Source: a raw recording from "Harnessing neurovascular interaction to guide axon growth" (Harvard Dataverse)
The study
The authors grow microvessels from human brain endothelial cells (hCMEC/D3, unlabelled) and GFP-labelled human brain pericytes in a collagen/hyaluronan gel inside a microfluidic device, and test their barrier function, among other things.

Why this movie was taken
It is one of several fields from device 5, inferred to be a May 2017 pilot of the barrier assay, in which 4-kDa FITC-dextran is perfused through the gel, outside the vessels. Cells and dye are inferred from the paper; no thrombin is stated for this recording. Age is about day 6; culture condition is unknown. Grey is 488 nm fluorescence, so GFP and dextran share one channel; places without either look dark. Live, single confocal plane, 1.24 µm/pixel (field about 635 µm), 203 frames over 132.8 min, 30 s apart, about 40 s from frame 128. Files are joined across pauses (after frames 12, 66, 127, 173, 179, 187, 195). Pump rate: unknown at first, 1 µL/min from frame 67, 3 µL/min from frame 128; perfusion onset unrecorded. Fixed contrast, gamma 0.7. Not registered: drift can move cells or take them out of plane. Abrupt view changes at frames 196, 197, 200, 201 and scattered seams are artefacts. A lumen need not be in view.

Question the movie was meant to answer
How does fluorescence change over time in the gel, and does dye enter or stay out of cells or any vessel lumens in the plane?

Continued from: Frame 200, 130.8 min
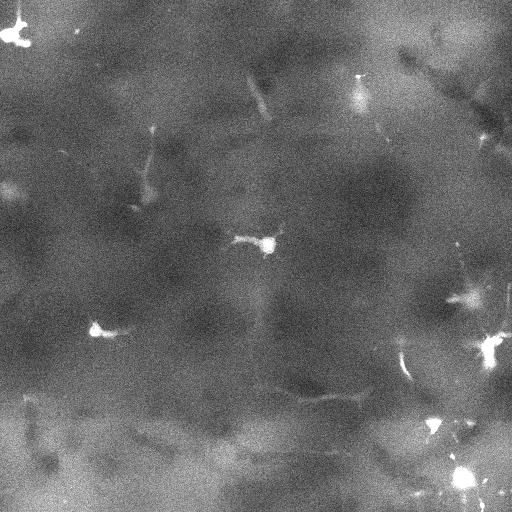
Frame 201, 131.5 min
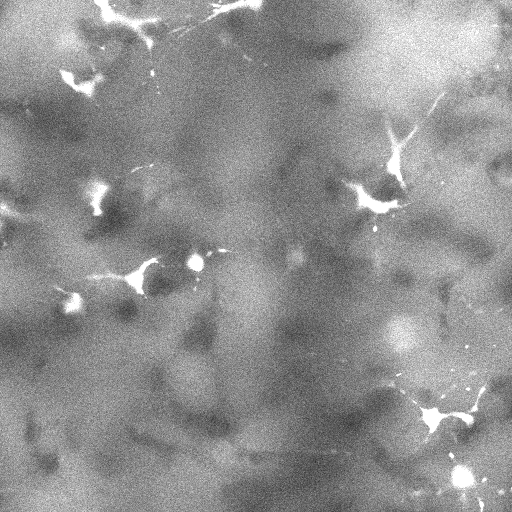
The pericytes are intact, and the familiar plane has returned within about 40 s. The crescent-shaped and forked cells, the triangular cell with its rounded neighbour, and the star-shaped cell with beaded arms all reappear in their earlier arrangement. This further supports a brief visit to another depth over most of the field rather than loss and regrowth. The fork's longer arm again shows a gap before its distal segment, probably where it leaves the focal plane.

Dextran's rise is ending. Compared with the same plane at 130.2 min, the gel beyond the fork is only about 4% brighter and the far gel is essentially level, so the large brightening since the last frame comes from the change of view.

The pockets between the crescent and forked cells and beside the triangular cell remain at about two-thirds of the gel's signal, consistent with unlabelled cells or dense matrix admitting less dextran. The long dark band from the other depth is not visible in this plane, so it does not run through it as a vessel, and its identity stays open. No walled lumen is shown.

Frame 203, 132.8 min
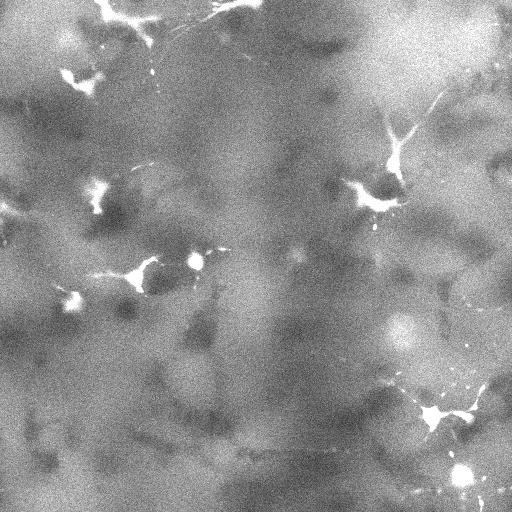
The pericytes hold steady in this last stretch, apart from a shared drift of about 2 µm, and dextran has reached a plateau with no further measurable rise. The forked cell's longer arm now looks nearly continuous, supporting the view that its gap was a focus effect. A hair-thin GFP process from the triangular pericyte also becomes clearer along the edge of the dark pocket, reaching toward its rounded neighbour. Other fine processes sharpen too, so a slight focus change is likelier than growth. The process may mean these two pericytes share contact with an unlabelled cell in the pocket.

Over the whole recording, dextran first permeated the gel slowly, then roughly doubled within about 10 min as a broad wave crossed from the far pericytes, probably carried by flow, before levelling off. Bright and dim gel grew by nearly the same factor, so the pattern probably reflects how much dye each region holds more than how fast dye reaches it. Several pockets bordered by pericytes stayed at about two-thirds of the gel's signal without catching up; unlabelled cells, perhaps endothelial, or dense matrix fit best. GFP hides any dye entering the pericytes, and no walled lumen ever came into view, so this field shows dye spreading through the gel but does not test the endothelial barrier.

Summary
Human brain pericytes, labelled with GFP, sit at several depths in a collagen/hyaluronan gel that lets 4-kDa FITC-dextran through, whereas intact cells should largely exclude it. At first nearly all the signal was pericyte GFP in almost black gel. Counting recording pauses, a dextran haze began after about 10 min beside the elongated pericytes and reached the far pericytes roughly 12 min later. It then rose slowly and steadily for well over an hour, with no clear change when the pump reached 1 or 3 µL/min. From about 120 min this changed: gel signal roughly doubled in some 10 min, about ten times the earlier rate, as a broad wave crossed from the far pericytes toward the elongated ones in about 4 min, then levelled off near 130 min. Dye-poor pockets brightened in proportion and stayed darker. Pericyte bodies drifted together rather than migrating. Focus also drifted, so many early processes left view, and several frames, including some at 119.7 and 128-131 min, visited other depths.

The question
This movie answers the question partly. Gel fluorescence rose in three phases: slow entry from one side, a fast wave from the opposite side, and a plateau. The wave crossed about 500 µm in about 4 min; diffusion alone, at about 150 µm²/s for this dextran in water (PMC3821608), would need roughly a quarter of an hour from the field's edge, so flow probably helped, although a broad gradient from a distant source could also sweep past. Three other fields of the device brightened in the same direction at nearly the same time, and GFP structures that stayed in focus did not brighten, so a local focus or lamp change is unlikely. The trigger is unknown, as 3 µL/min had begun about 40 min earlier. Pockets beside the triangular pericyte and between the crescent and forked pericytes stayed at about two-thirds of the surrounding signal through the wave, neither lagging nor catching up. Unlabelled cells could do this, blurred by gel above and below, but so could dense matrix. GFP masks entry into pericytes. No walled lumen appeared, so vessel barrier function was not tested.

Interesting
1. Pericytes partly enclose dye-poor pockets about 30-45 µm across, and at another depth a dark band about 150 µm long appears twice, half an hour apart. These could be unlabelled endothelial cells or a cord in contact with pericytes. The dark regions are clear, but their identity is uncertain. A z-stack with CD31 and nuclear staining would test it.

2. Some pericytes may be losing processes. The triangular cell's neighbour has several tapering arms at first, beaded arms later, and a compact body with short beaded fragments at the end. Its body also goes from hazy to sharp, so the plane moved through it, and the central pericyte blurs away as its arms vanish; defocus may explain much of both. Stress, light damage or normal remodelling are possible; confidence is low. Registered z-stacks with a viability dye and low-light and no-perfusion controls could separate these.

3. Bright and dim gel regions, tens to hundreds of micrometres across, persist and nearly all double together during the wave. Fixed local factors, such as matrix density or hyaluronan limiting how much dye fits, or uneven optics, explain this better than slow access; confidence is moderate for the pattern, low for the cause. Matrix reflection imaging, hyaluronan staining, FRAP and cell-free gels would help.

